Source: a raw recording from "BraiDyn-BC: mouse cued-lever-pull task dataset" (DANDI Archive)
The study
A shared dataset pairing wide-field cortical calcium imaging with behaviour while 25 water-restricted, head-fixed mice learned over 15 sessions to pull a lever with the right forelimb within 1 s of a tone and hold it for water.

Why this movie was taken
It is one excerpt of many, not chosen for its content. Awake male, VGluT1-Cre::Ai162, 214 days old, training day 13 (68 of 250 trials rewarded). GCaMP6s in excitatory neurons reports population calcium, through intact skull. Left panel: blue-excited fluorescence, fixed contrast. Right: blue minus violet dF/F, reducing blood-flow signals (some remain on vessels), against each pixel's 25th percentile in the clip; -6.3% black, +32.3% white. Olfactory bulbs top, visual cortex bottom, left hemisphere left. Clip 0-59.4 s, 199 frames, about 0.3 s each (9 raw frames averaged, blurring faster events); scale not recorded. Tones with successful pull: 3.8, 19.6, 55.1 s; water: 4.7, 20.2, 56.0 s; missed tones: 28.5, 35.6, 40.2, 48.6 s. Pulls outside rewarded trials include 7.3-8.9, 11.4-15.6 (intermittent), 24.7, 31.4, 44.3, 50.9 and 57.3-58.1 s. Load-sensor movement is highest at 6-10 s.

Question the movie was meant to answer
How does activity across dorsal cortex relate in time and place to tones, lever pulls, licking, water and body movement?

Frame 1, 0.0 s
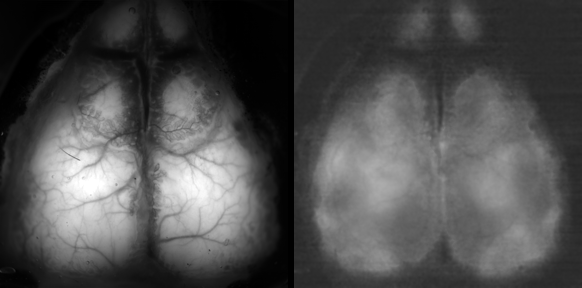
The dorsal cortex of this awake mouse is already active before the first tone, with calcium above its low reference level across both hemispheres. The GCaMP6s signal pools excitatory cells, probably weighted toward superficial layers and neuropil: spikes and synaptic input let calcium in, and the indicator's slow decay, with the averaging, turns fast firing into a smooth regional signal. The blue-excited view shows the tissue itself, with pial vessels absorbing light over both hemispheres, the midline sinus between them and the olfactory bulbs in front.

Thalamic input brings touch, sound and vision to their cortical areas, frontal motor areas help drive the forelimb, and callosal fibres couple the hemispheres. The right forelimb is controlled mainly by left sensorimotor cortex, so the test is whether tones, pulls, licking and water recruit distinct areas or a shared, arousal-like wave.

Now, calcium is highest in broad central patches, probably limb and trunk somatosensory cortex, somewhat stronger on the left, and also raised at the posterior edges and in the bulbs. Posteromedial cortex and a lateral patch in each hemisphere are quieter. This roughly mirrored pattern suggests ongoing posture, whisking or sniffing, though one frame cannot say whether it is rising or fading.

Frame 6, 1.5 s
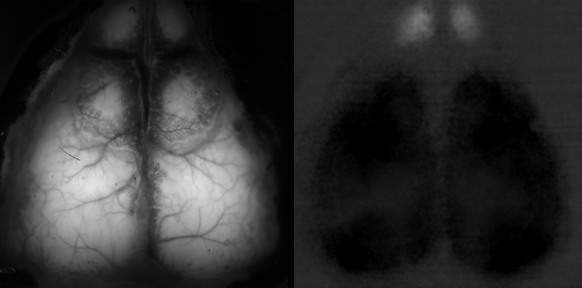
The dorsal cortex is quietening as a whole before any tone: the state seen at 0 s was the tail of an earlier active episode. Frontal and motor areas drop first, going dark by about 0.6-0.9 s, while the central somatosensory patches persist longest with a band running back and outward. By 1.5 s nearly all cortex is below its reference level, including the posterior visual areas.

Both hemispheres fall together, which suggests a shared loss of drive, perhaps a pause in movement or lower arousal, with callosal and thalamic inputs falling together. GCaMP6s decay stretches the fall, so spiking probably dropped earlier and more sharply. Delayed blood-volume changes, incompletely removed, could deepen the dip.

The olfactory bulbs do the opposite, rising by about 0.6-0.9 s and staying high. Their VGluT1-expressing mitral and tufted cells are probably driven by sniffing or odour through the nose, so bulb output is separable here from cortical state.

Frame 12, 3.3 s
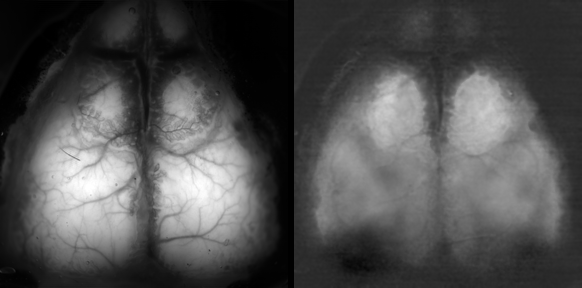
The cortex switches from quiet to strongly active in about 0.6 s, led by frontal motor areas. Excitatory cells there raise calcium equally in both hemispheres from 2.7 to 3.3 s, to about 21% dF/F, with a weaker rise across somatosensory and lateral cortex. The posterior visual areas lag, staying near or below reference, most clearly on the left, so the recruitment is broad but not uniform.

This begins before the 3.8 s tone, so the tone cannot have caused it. No pull or lick contact is logged here, and body movement is low (about 0.2 of the session average over 2-4 s), so an arousal shift, anticipation or a small unlogged face movement is likelier than pulling, licking or a large postural adjustment. Thalamic and neuromodulatory drive probably combine with corticocortical and callosal excitation; in other mice, ongoing cortical fluctuations are also largely bilateral (PMC6510533). The frontal patches' sharp edges partly follow overlying bone and vessels.

Earlier, a small lateral patch, probably in or near whisker cortex, rises at 1.8-2.1 s, stronger on the right, then fades, perhaps after whisking. The bulb signal falls by about 2.4 s and recovers only faintly, separating it from cortical state.

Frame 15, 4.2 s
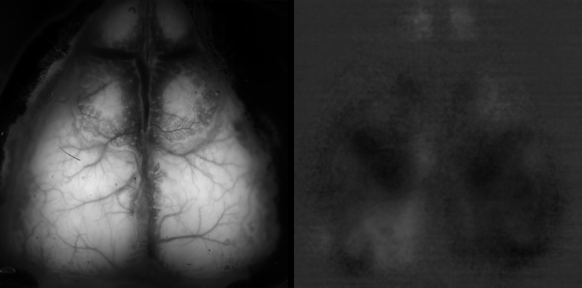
The cortex shuts down its frontal surge almost as fast as it raised it. Frontal calcium has already fallen to about a third by 3.6 s and is at reference by 3.9 s, so the 3.8 s tone probably did not start this decline. Given the slow indicator, firing probably stopped abruptly as a brief burst of thalamic and neuromodulatory drive ended. Both central, probably limb and trunk, somatosensory areas fall along with frontal cortex and sink below reference by 4.2 s. The burst is therefore not handed on to body cortex, which fits the lack of any logged pull, lick or strong body movement; residual blood-volume change may deepen the dip.

Around the tone, small paired patches appear in posterolateral, probably visual, cortex by 3.9 s, weak and mainly on the left. By 4.2 s the left hemisphere has a wider posteromedial rise, likely medial visual or retrosplenial cortex. Sound, anticipation or altered state could each contribute. Left forelimb cortex shows no rise yet, as expected before the successful pull, which is logged only from 4.6 s; the right frontal area is slightly raised.

The bulbs rise slightly with the frontal peak at 3.3 s and then stay level while cortex falls, so here they neither follow nor oppose it.

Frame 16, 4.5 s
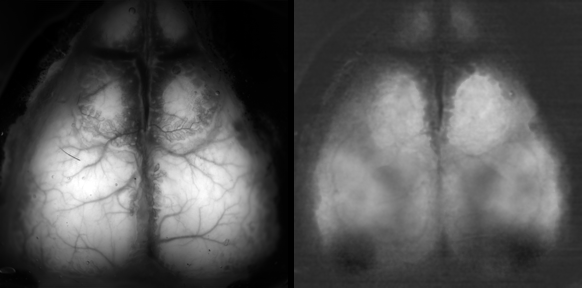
The dorsal cortex now ignites on both sides within a single 0.3 s step, during the successful trial and about 0.7 s after its tone. Excitatory cells in frontal motor areas and lateral somatosensory cortex, probably whisker and mouth regions, go from near or below reference to about 16-23% dF/F. The pull is logged from 4.6 s, within this averaged frame, and the first lick contact only at 4.8 s, so the burst suits starting the pull better than licking or a direct sound response. Frontal calcium is already at its peak here, so the rise probably began at or just before the pull. Water comes at 4.7 s, so reward probably did not start this, though the averaging window reaches it.

The right frontal area is slightly stronger than the left, so a right-forelimb command alone cannot explain the pattern; shared arousal, preparation of the mouth for licking and callosal coupling probably add to it. Recruitment is still selective: central, probably limb and trunk, patches rise less than their surroundings, and posterolateral visual cortex stays at or below reference. The bulbs are modestly raised together with cortex.

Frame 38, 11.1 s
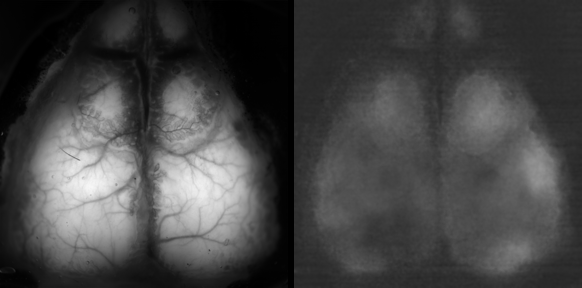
Excitatory activity changes hands, from frontal motor cortex to body sensory cortex, as the pull and reward give way to vigorous body movement. Central, probably limb and trunk, somatosensory areas rise by 4.8 s, as the first pull begins and frontal calcium already falls, and hold at about 15% dF/F while the frontal surge fades by 5.7 s. They then double by 6.6-6.9 s, more on the left (about 30%), as movement builds but before the 7.3 s pull, so that pull did not start the rise; touch and proprioceptive feedback from the moving body probably contribute.

By the 7.3-8.9 s pulls the strongest calcium has moved posterolaterally on the left, perhaps to posterior whisker cortex and its neighbours, and stays there near 31% until 8.7 s. Frontal cortex sinks towards reference during these pulls, so a pull does not require a frontal surge. By 9.0 s lateral frontal cortex is below reference, and by 9.9 s mainly the posterior visual edges remain raised. This could be sequential recruitment or a travelling wave.

The bulbs lag the body areas: they climb steeply only from about 7.5 s, peak near 9.0 s while central cortex is falling, and fade as movement ends, which makes movement-linked sniffing likely. By 11.1 s frontal and right lateral cortex rise again, just before the next pull.

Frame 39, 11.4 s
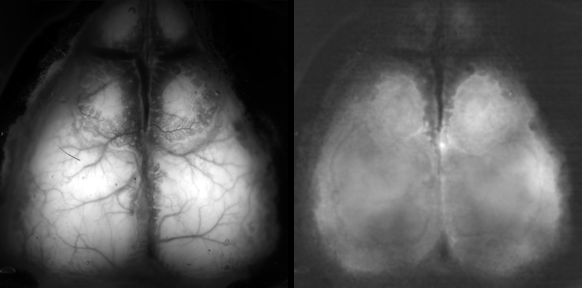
The cortex jumps from patchy activity to near-global activation in one 0.3 s step, as a pull begins at about 11.4 s with no tone or water; lick contacts follow from 11.5 s. Excitatory cells in the right lateral (probably whisker or mouth) and frontal areas, already raised at 11.1 s, stay among the strongest. Left frontal cortex and both central, probably limb and trunk, areas now join them, unlike at 4.5 s, when central cortex lagged. Posteromedial cortex rises least.

The bilateral spread, without left dominance, suggests that licking, shared arousal and whole-body movement add to any right-forelimb command, probably through thalamic, neuromodulatory and callosal drive. Because pull, first licks and rise share one averaged frame, command cannot be separated from sensory feedback.

The bulbs stay near their low level and do not join, so the cortical onset is not accompanied by bulb activation. The intense midline point and the bright lines along vessels are probably residual blood signal or slight brain movement, which may also inflate the broader rise.

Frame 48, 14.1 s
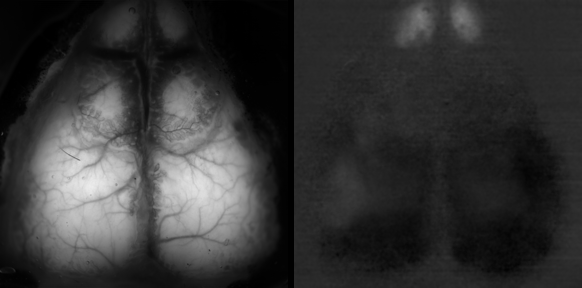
The cortex switches off in sequence from front to back after the 11.4-11.9 s pull, and a second brief pull at 13.0-13.3 s does not reignite it. Frontal motor calcium drops first, nearing reference by 12.6 s and falling below it by 12.9 s, so that second pull happens while frontal cortex is in its trough. Central, probably limb and trunk, areas, a left posterolateral band (probably posterior whisker cortex) and posterior visual areas outlast it. Central cortex holds a plateau of about 7-8% from 12.9 to 13.5 s, around the second pull, then fades by 13.8 s. By 14.1 s the visual areas and right lateral cortex are below reference, while frontal cortex has recovered close to it.

Indicator decay alone would not readily give this order, so sensory populations probably kept firing longer, perhaps driven by touch, proprioception and whisking. The same order at 0-1.5 s and after the 4.5 s surge suggests a recurring motor-to-sensory sequence; residual blood signal may deepen the late dip.

The bulbs, silent at the onset, brighten strongly by 12.0-12.6 s and stay raised, so sniffing may follow the cortical burst.

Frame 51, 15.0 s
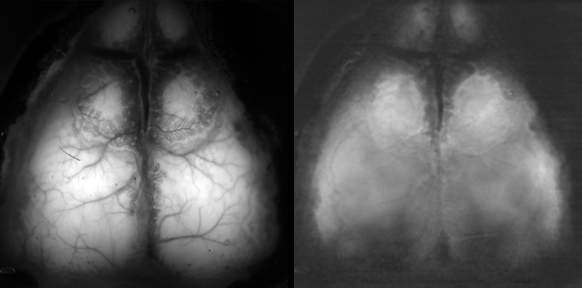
The cortex re-ignites in two stages, a slow local rise and then a near-global burst, with no tone or water nearby. From 14.4 to 14.7 s excitatory cells in central and lateral sensorimotor cortex raise calcium weakly, more on the left, while frontal cortex stays near reference. No pull is logged between 13.3 and 15.0 s, so this left bias precedes the next pull. It could be forelimb preparation or posture rather than feedback, though the left posterolateral area was already slightly raised at 14.1 s, so leftover activity could contribute.

By 15.0 s, as the pull begins, frontal motor and lateral, probably whisker and mouth, cortex leap past the central patches on both sides, and posterior visual cortex lags. This resembles the 4.5 s ignition, so water is not needed for that pattern; lick contacts start only at 15.2 s, so shared arousal or motor preparation, spread by thalamic and callosal drive, is likelier than feedback from the tongue.

The bulbs stay raised through 14.7 s and dip partly as cortex ignites, perhaps marking a change in sniffing.

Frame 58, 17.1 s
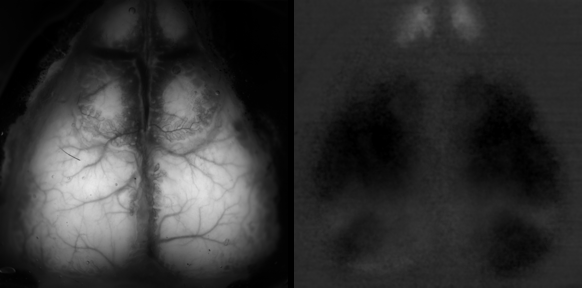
The cortex shuts down from front to back again, and here the quiet phase itself moves backward. By 15.6 s, as the logged pulls end, frontal motor excitatory cells are losing calcium while central, probably limb and trunk, somatosensory patches persist on both sides. By 16.2 s frontal cortex is near reference, leaving those patches, a posterolateral band (perhaps posterior whisker cortex) and posterior visual areas raised. Frontal cortex is deeply below reference by 16.8 s. At 17.1 s its medial part recovers while the trough deepens in central and lateral sensorimotor cortex and reaches lateral visual areas.

That sequence strengthens the case for a repeating motor-to-sensory wave over uniform indicator decay, perhaps with sensory feedback outlasting motor drive; delayed blood-volume change could still shape the trough. Its near symmetry suggests shared state rather than right-forelimb control.

The bulbs brighten by 16.2 s and dim by 17.1 s, again consistent with sniffing after a cortical burst. The recurring midline spot at 15.3 s is probably blood signal or brain movement.

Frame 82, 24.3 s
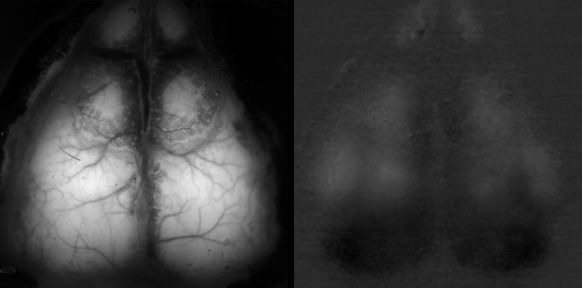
The second rewarded trial recruits dorsal cortex without a frontal burst: lateral and then body somatosensory areas lead instead. At 18.3 s, weak frontal and left lateral, probably whisker, activity replaces the trough. Small paired posterolateral visual patches are raised by 18.6 s, about 1 s before the 19.6 s tone, and again at 19.5 s, so the tone did not start them; anticipation or changing state is likelier.

The pull and water come at 20.1-20.2 s. By 20.4-20.7 s lateral, probably whisker and mouth, cortex reaches about 13-18% on both sides while frontal cortex stays near 10%, half its value at 4.5 s. Pulling, licking (contacts 20.3-21.1 s) and arousal could all contribute; the intense midline and vessel signal suggests residual blood signal or brain movement too. Central, probably limb and trunk, patches climb to a peak near 21.6 s, more on the left, as the pull ends, suiting body feedback. Frontal cortex is weak by 21.9 s, and the patches barely outlast the collapse at 23.1 s.

The bulbs rise from 19.8 s, are strong by 21.9 s and still bright at 23.1 s. By 24.3 s they have faded, while frontal and left-biased somatosensory cortex rises weakly before the 24.7 s pull, perhaps in preparation, and visual cortex is still in its trough.

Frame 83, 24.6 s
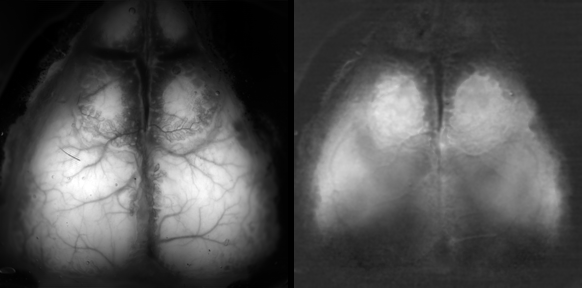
The cortex ignites again within one 0.3 s step, around an unrewarded pull at 24.7 s that no tone prompted. Excitatory cells in both frontal motor areas and in lateral, probably whisker and mouth, cortex go from barely raised to strongly active. The central, probably limb and trunk, patch that led on the left at 24.3 s is now overtaken. This repeats the 15.0 s pattern of weak central activity followed by a frontal and lateral burst, and again neither tone nor water is needed.

Left frontal cortex is now brighter than right (about 25 against 18%), the reverse of 4.5 s. This fits right-forelimb command, although the averaging window includes the pull and the start of a lick contact (24.8 s), so command and feedback cannot be separated. The strong right-hemisphere rise still points to shared arousal or orofacial movement, probably spread by thalamic and callosal drive.

Visual cortex only climbs out of its trough to near reference, so recruitment remains selective. The bulbs stay near reference, so their output does not rise with the cortical onset. Sharp midline and vessel edges suggest slight brain movement or residual blood signal.

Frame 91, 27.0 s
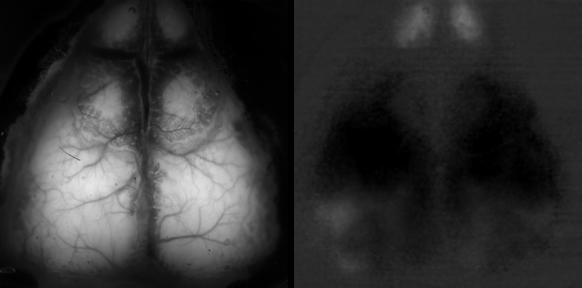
The cortex runs its whole front-to-back sequence again in about 2.4 s around one brief, unrewarded pull, so neither reward nor prolonged pulling is required. Frontal calcium already falls at 24.9 s as central, probably limb and trunk, areas fill in. By 25.8 s frontal cortex is below reference, except for a small left medial patch, while central areas and a left posterolateral focus, perhaps posterior whisker cortex, stay raised.

Posterior visual cortex rises from near reference at 24.6 s to clearly raised by 25.5-26.1 s. That late gain cannot be slow indicator decay, and suggests delayed recruitment by corticocortical spread, visual input or movement-related arousal.

Sensory activity then collapses by 26.7 s. At 27.0 s the trough is deepest in bilateral central and lateral sensorimotor cortex as medial frontal cortex recovers, so the quiet phase moves backward too; delayed residual blood signal could deepen it.

The bulbs, faint at 24.9 s, are strong by 25.5 s and fading at 27.0 s, again consistent with sniffing after the burst.

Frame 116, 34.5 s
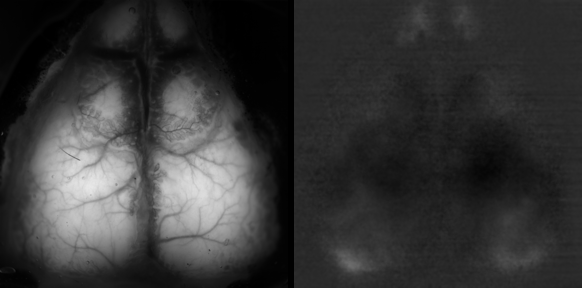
The cortex stays weakly and patchily active through a missed tone, then responds to an unprompted pull with lateral and body sensory cortex rather than a frontal burst. By 28.2 s, before the 28.5 s tone, paired frontal motor areas and a right lateral focus, probably whisker or mouth cortex, are raised. Lateral activity then grows slightly on both sides to about 7-9% at 29.1 s and fades by 29.7 s, with little body movement. Tones can trigger whisker twitches in other mice (PMC13326863), but the right focus was already active, so a tone response is uncertain. By 30.0-30.6 s medial bands, likely retrosplenial cortex, rise on both sides, perhaps with changing arousal.

As the 31.4 s pull and licks begin, lateral cortex, already near 10%, climbs to 16-19% while frontal cortex reaches only about 8%. At 32.1 s activation is near-global but strongest in central and lateral somatosensory cortex, suiting sensory feedback. By 33.3 s frontal cortex is below reference while a left posterolateral band persists. The trough then reaches central cortex, deeper on the right, as the posterior visual edges brighten at 34.2-34.5 s: a new gain, not slow decay.

The bulbs sit below reference at 30.6 s and are raised by 32.1 s, consistent with quiet breathing giving way to sniffing.

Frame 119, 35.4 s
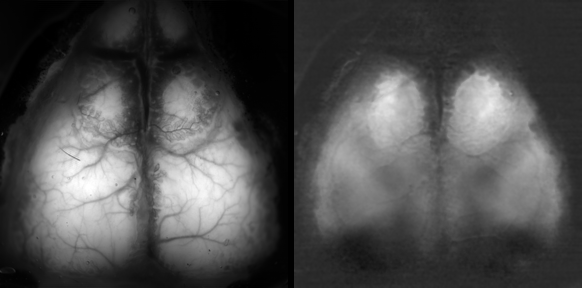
Frontal motor cortex leads a new two-stage ignition, starting before the missed 35.6 s tone. Its excitatory cells rise weakly and almost equally on both sides by 34.8 s and creep to about 8% at 35.1 s, with lateral, probably whisker and mouth, cortex only slightly raised. By 35.4 s both burst together, frontal cortex to about 25%. That averaging window may just touch the tone, but the earlier rise points to arousal, anticipation or a small orofacial movement. No pull or lick contact is logged here and body movement is about half the session average, so, as at 3.3 s, a strong frontal burst needs no lever action and does not ensure a correct response.

Central, probably limb and trunk, areas stay in paired troughs through 35.1 s, then rise least among the activated sensorimotor areas. Weak central activity, seen before the 15.0 and 24.6 s bursts, is therefore not a required trigger. The troughs could be recovery or inhibition after the last sensory phase, or residual blood signal.

Visual cortex reverses its late gain and sinks below reference. The bulbs stay near reference. The midline flash that accompanied the pull-and-lick bouts is absent, which makes a brain-movement artefact an unlikely source of this burst.

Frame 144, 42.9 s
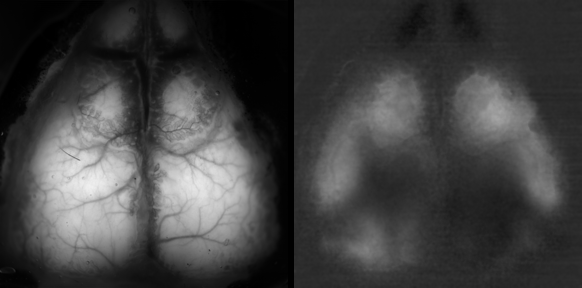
The cortex completes its motor-to-sensory sequence without a logged pull or lick, then enters several seconds of sustained frontal and lateral activity through another missed tone. By 36.6 s frontal and anterior lateral cortex are deeply below reference, while posterior cortex is raised, most at its left edge. The trough reaches left visual cortex by 37.5-37.8 s, while a small right visual patch persists. Shared arousal or unlogged movement could drive this.

From about 38 s frontal and then lateral, probably whisker or mouth, areas recover on both sides, with the lateral lead alternating between hemispheres. The left leads at 39.9 s; the right then jumps from about 5 to 11% in the frame containing the 40.2 s tone and reaches 16% at 40.5 s. Tones can trigger whisker twitches in other mice (PMC13326863), so a tone-linked face response is possible, though similar lateral foci also arise without tones. By 42.9 s frontal and lateral cortex are both near 10-13% while central, probably limb and trunk, areas stay near reference. Body movement is then about a tenth of average and no lick is logged, which fits a still body with an active face or a waiting state. Left visual cortex flickers on and off, so its activity is not tied to frontal activity.

The bulbs flare at 36.6 s, then stay below reference from about 38 s, suggesting that sniffing gives way to quieter breathing.

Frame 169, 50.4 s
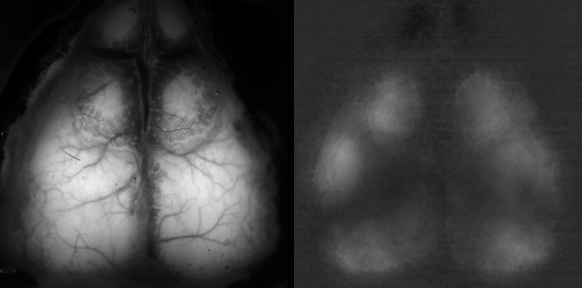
The cortex repeats its motor-to-sensory sequence around the unrewarded 44.3 s pull, then rebuilds frontal and lateral activity after another missed tone. At 44.1 s frontal and lateral, probably whisker or mouth, excitatory cells, already raised for several seconds, lead. By 45.3 s central, probably limb and trunk, areas and a left posterolateral band dominate, suiting sensory feedback as body movement rises. The tissue fluorescence itself also brightens over left central cortex, so the blood correction did not create this rise.

By 46.8 s almost all cortex is below reference, deepest in frontal and anterior sensorimotor areas. Frontal cortex recovers from 47.4 s, before the 48.6 s tone, as the trough moves to central and left visual cortex. Paired posterolateral visual patches and weak central activity appear at 48.6-48.9 s, around the tone. Activity is low again at 49.2 s, but by 49.5 s, about 0.9 s after the tone, frontal cortex rises to about 10% on both sides with lateral cortex and holds through 50.4 s, with no pull or lick and almost no body movement. This could be a late response, anticipation or shared arousal.

The stronger lateral focus switches from right to left by 50.4 s, perhaps reflecting one-sided whisker input, while both visual areas rise before the 50.9 s pull. The bulbs flare from 45.3 s, but the right outlasts the left, possibly through unequal nasal airflow.

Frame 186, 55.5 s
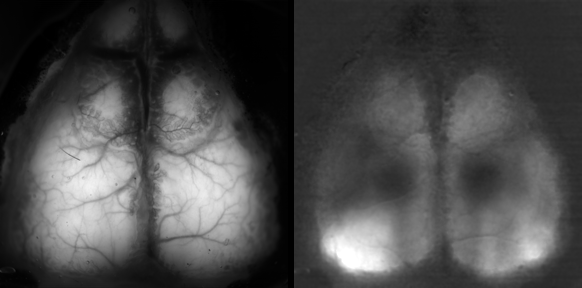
The cortex completes one more motor-to-sensory sequence, then enters the successful trial from a different state. After the 50.9 and 51.5 s pulls, activation is broad but lateral and posterior more than frontal, peaking near 51.9 s. By 52.8 s frontal cortex is deeply below reference and a right posterolateral focus outlasts the rest, so the left focus seen in earlier sequences is not fixed. The trough reaches lateral and visual cortex by 53.4-53.7 s.

At 54.3-54.6 s, before the 55.1 s tone, medial frontal, midline (probably retrosplenial) and posterolateral visual areas rise on both sides, while central, probably limb, cortex sits in paired troughs. Body movement is about a tenth of average, so this may be a still, perhaps attentive, state. Visual cortex then falls back almost to reference by 55.2 s and surges at 55.5 s to about 20-30%, far more widely on the left. This comes about 0.4 s after the tone but before the logged pull (55.9 s) and licks (56.2 s), so it cannot be lever feedback; tone-linked attention, an eye or face movement or visual input remain possible. Weaker paired patches surrounded the other two successful tones, but also the missed 48.6 s tone, so they do not predict success. Left limb cortex shows no pull signal yet.

The bulbs, bright through 52.5 s, fall below reference by 54.0 s, consistent with quieter breathing.

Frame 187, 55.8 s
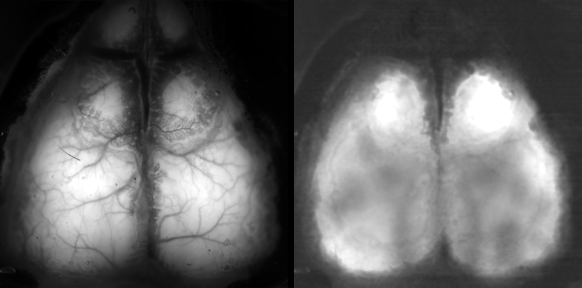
The dorsal cortex adds a strong bilateral motor burst to the visual activity already under way, about 0.7 s after the tone and just before water. Within 0.3 s, excitatory cells in frontal motor areas go from modestly to intensely active, over 30% dF/F and the strongest frontal burst so far, with the wider peak on the right, and lateral, probably whisker and mouth, cortex rises on both sides. The lag matches the 4.5 s ignition, and here too the pull starts (55.9 s) inside the averaged frame while the first lick contact comes later (56.2 s). The burst therefore probably accompanies starting and holding the pull, perhaps with preparation for licking, rather than licking or reward itself, although averaging may include the 56.0 s water.

The right frontal bias again argues against right-forelimb command alone; shared arousal or orofacial drive, spread through thalamic and callosal input, probably contributes. Central, probably limb, areas leave their troughs but remain among the weaker regions.

Unlike at 4.5 s, visual cortex is raised, and on the left it led the motor burst and now eases from its peak. The front-to-back order is therefore not obligatory. The bulbs recover only to about reference, giving no sign of strong sniffing.

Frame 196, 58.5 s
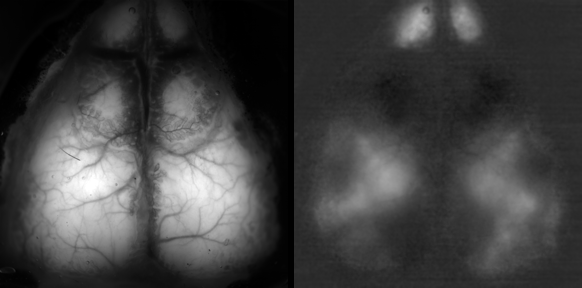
The cortex hands activity from frontal motor to body somatosensory areas during and after reward, repeating the first trial's sequence. Frontal calcium halves by 56.4 s and is near reference by 57.0-57.3 s, although the pull lasts until 56.9 s and lick contacts until 56.6 s, so neither holding nor drinking sustains the burst. Visual cortex also fades by 56.7 s, while central, probably limb and trunk, excitatory cells climb on both sides to a left-biased peak near 57.6-57.9 s. This climb is a true gain rather than slow decay. It begins during the rewarded pull, before the 57.3-58.1 s pulls, so feedback from holding the lever, posture and licking may start it, with the later pulls adding to it. Those later pulls bring no new frontal rise.

A left posterolateral band is present by 57.0 s. Its right counterpart appears around 57.6 s and reaches toward lateral visual cortex by 58.2 s, suggesting delayed spread or whisker input. By 58.5 s frontal cortex is below reference and central areas are fading.

The bulbs rise steadily from about 56 s and are strong by 58.2-58.5 s, probably with renewed sniffing. The midline flash at 56.4 s is likely brain movement or blood signal.

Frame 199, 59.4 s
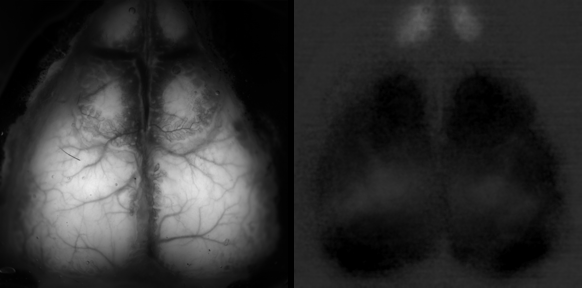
The dorsal cortex shuts down about 1 s after the last pull, but here the quiet closes in from both ends. Frontal motor excitatory cells, already below reference at 58.5 s, sink deeper by 59.1 s. Visual cortex, still raised on the right at 58.5 s, falls below reference by 59.1 s, with deep bilateral troughs at 59.4 s. The central, probably limb and trunk, areas last longest, more on the left, and end near reference. The strict backward march of quiet in earlier notes is therefore not a fixed rule.

The central fall, from about 20 to near 0% in 1.2 s, could be mostly GCaMP6s decay once firing stops. Body movement averages 1.8 times the session mean over these last two seconds, so it is uncertain whether the body became still as the cortex fell. The troughs may reflect a shared loss of arousal drive, deepened by residual blood signal. The tissue fluorescence dims too, so the blood correction alone did not create the fall.

The bulbs fade later than frontal cortex and are still raised at 59.4 s, consistent with sniffing that outlasts the motor burst and then slows.

